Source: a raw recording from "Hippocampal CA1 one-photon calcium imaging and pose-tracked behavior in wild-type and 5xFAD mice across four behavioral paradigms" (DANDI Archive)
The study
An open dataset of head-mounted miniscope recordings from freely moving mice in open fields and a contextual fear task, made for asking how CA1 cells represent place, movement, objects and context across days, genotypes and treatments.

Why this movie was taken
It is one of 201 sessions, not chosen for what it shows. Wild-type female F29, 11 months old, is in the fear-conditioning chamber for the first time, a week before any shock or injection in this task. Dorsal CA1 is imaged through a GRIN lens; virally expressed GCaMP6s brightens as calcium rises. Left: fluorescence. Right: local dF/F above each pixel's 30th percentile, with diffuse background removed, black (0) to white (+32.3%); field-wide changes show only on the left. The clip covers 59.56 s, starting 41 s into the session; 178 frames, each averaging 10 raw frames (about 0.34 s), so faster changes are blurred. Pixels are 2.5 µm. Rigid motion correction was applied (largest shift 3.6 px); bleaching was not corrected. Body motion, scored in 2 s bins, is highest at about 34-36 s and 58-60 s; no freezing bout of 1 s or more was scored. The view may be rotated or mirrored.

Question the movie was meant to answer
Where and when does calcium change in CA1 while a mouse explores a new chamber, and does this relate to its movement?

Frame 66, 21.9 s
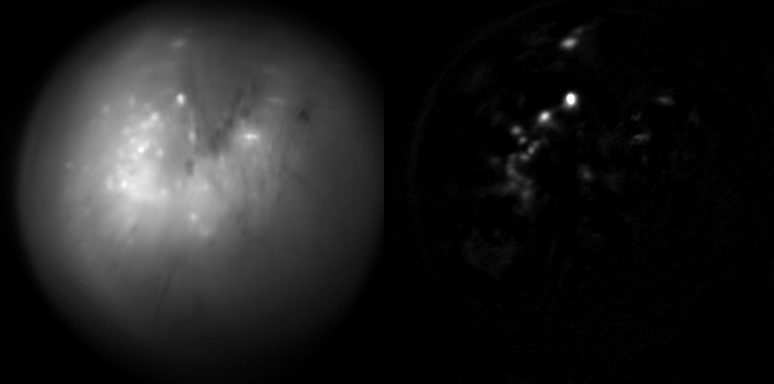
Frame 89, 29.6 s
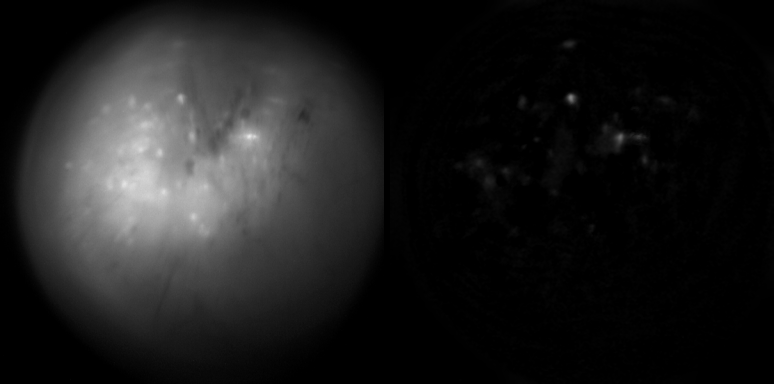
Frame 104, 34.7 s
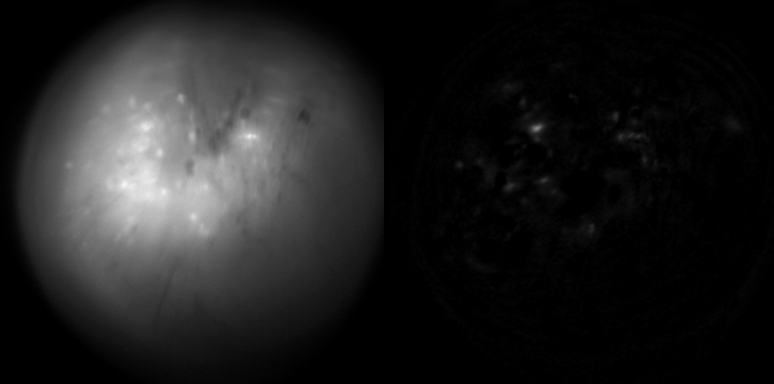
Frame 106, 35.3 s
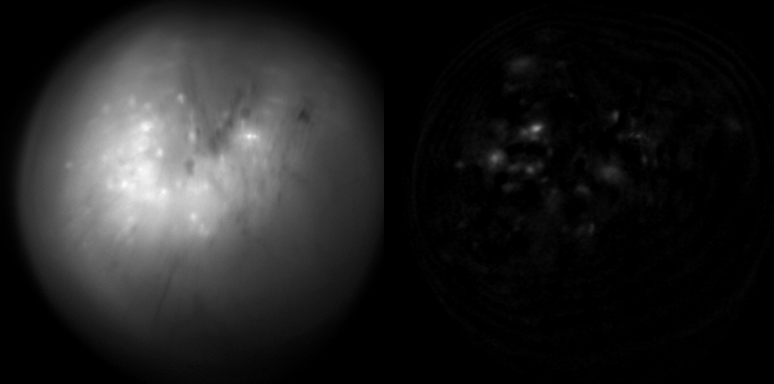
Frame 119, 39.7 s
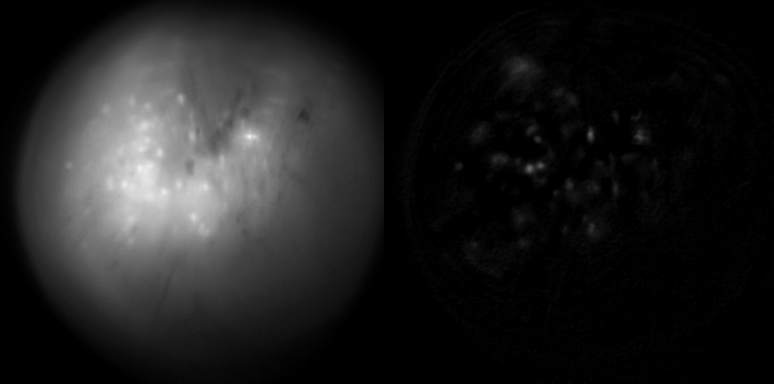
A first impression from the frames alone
A round area shows as a faint disc, then a C-shaped arc, then a dark centre with a faint border. A faint disc is visible at 21.9 s. At 47.4-49.1 s a clear C-shaped arc lies in about the same place, and at 52.5-54.2 s the area is dark with a patchy bright margin. By the sheet scale it is roughly 100 µm across. No note describes it. It lacks the strong rim signals that accompany the grainy patch nearby at other times. A local ring of calcium in neuropil or glia, a small slow wave, or a deep defocused source imaged as a ring by the GRIN lens could give this. So could the edge effect of background subtraction around a broad brightening.

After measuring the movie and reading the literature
The "calcium ring" is a moving dark disc
The patch, arc and dark-centred ring are best explained not as a calcium event but as what the display leaves when one faint, round, fixed-size shadow shifts about 80 µm between positions, probably an out-of-focus speck or bubble in the light path.

In mouse F29, the lower-left edge of the cell-rich region shows a faint patch, a C-shaped arc and a black centre with a patchy margin in the dF/F panel. Patches and arcs recur through the minute and do not form one sequence. If they were tissue events they might be a calcium ring in neuropil or glia.

What cannot be tested here comes first: the identity of the object, its surface, and whether it moves or only appears to by parallax.

Raw fluorescence shows a dark disc under six background treatments. Ratios of nearby raw frames show two overlapping discs of opposite sign. With both radii free, 12 of 16 chosen pairs fit one vacated and one newly covered place; in 11 of those 12 both radii are 25-28.5 px, about 62-71 µm. Most steps are about 30-35 px (75-88 µm), several completed in about a second or less. Four chosen pairs fitted poorly, one with the wrong sign pattern. In an unselected scan, 13 of 44 pairs met every criterion against 0 of 88 control fits; the other 31 show no demonstrable jump. Translation beat a growing ring in 16 of 16 pairs, with two more parameters.

The processing can account for all three looks. This is inferred from its recipe. Only values above each pixel's 30th percentile are shown, so where the disc often sits the baseline is low and its departure leaves a bright patch. A partial overlap leaves a crescent, and the disc itself clips to black. Averaging ten raw frames can blur faster movement but would not create a sharp translated disc, and the largest registration shift, 3.6 px, is far below the steps. The clip covers only one minute of a five-minute session.

Surrounding tissue is nearly still (residual shift SD 0.06-0.47 px). Disc position is partly predicted by registration residuals (R2 0.74; null maximum 0.48), which points to mechanics. Against this, steps do not follow body motion, rim movement is only weakly related, two of eight pairs show no rim change, and the index shares signal with its surround. The dimming is roughly 2-4% but too coarse to prove a shadow.

The best account is an out-of-focus speck, droplet or bubble, about 90% likely as a non-neural shadow. Of five other movies, F36 has a smaller moving dark disc with moderate fits; F05 has a ring that did not fit well; the rest show none by eye, but absence is not established. Minian's authors already warn of dirt on miniscope lenses. The record does not mention the disc, and no dataset paper was found. The lesson is modest: check raw frame ratios before reading rings from thresholded dF/F, and mask this region.

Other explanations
1. Growing calcium ring or wave in neuropil or glia: about 2%. Against: ring model loses in 16 of 16 pairs and radius is near-constant in 11 of 12 good pairs. The four poorly fitted pairs are not informative.
2. Background-filter edge effect alone: about 3%. Against: disc pairs are present in unfiltered raw frame ratios. The display does create the patch, arc and black centre from the disc.
3. Deep defocused source changing brightness in place: about 3%. Against: paired opposite discs about 30 px apart. Two or more sources alternating in antiphase with equal size and amplitude could mimic this, but would be contrived.
4. Mobile body in fluid or tissue beneath the lens: about 10-15%, a sub-case of the shadow account, not separable here.
5. Fixed speck with parallax versus a loose particle: unresolved. Coupling to registration residuals mildly favours parallax; inconsistent rim displacement (2 of 8 pairs show none) counts against a simple version.

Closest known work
PMC9205633 (Minian; opened at passages) is nearest: it notes 'anchoring artifacts resulting from dirt on the lenses' and offers a mask. Same: lens dirt in one-photon miniscope video. Differs: there it biases registration; a moving defocused disc that resembles a calcium ring is not in the passages read. What is left is only this instance and how it looks after thresholded dF/F.

PMC5871355 (CNMF-E; opened at passages): background from out-of-focus fluorescence, vessels and z drift; no moving disc in passages read.
PMC10362196 (opened at passages): cleaning a dirty lens during surgery.
PMC12068630: opened, no match for the artefact words.
PMC9265215 and PMC12405281: opened at passages, nothing relevant.
PMC12822624: only a short abstract available, no match.

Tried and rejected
Single-frame disc tracking: failed in many frames, held by bright cells and the search border. PCA with shift regressors: first component shows two opposite disc lobes. Automatic detector over six movies: not specific, F29 main no higher than several others. Body-motion correlation: none. Absolute versus fractional dimming: inconclusive. Black-border readout of registration shifts: no information. Single-radius fits were repeated with two free radii, a ring rival and control sites.

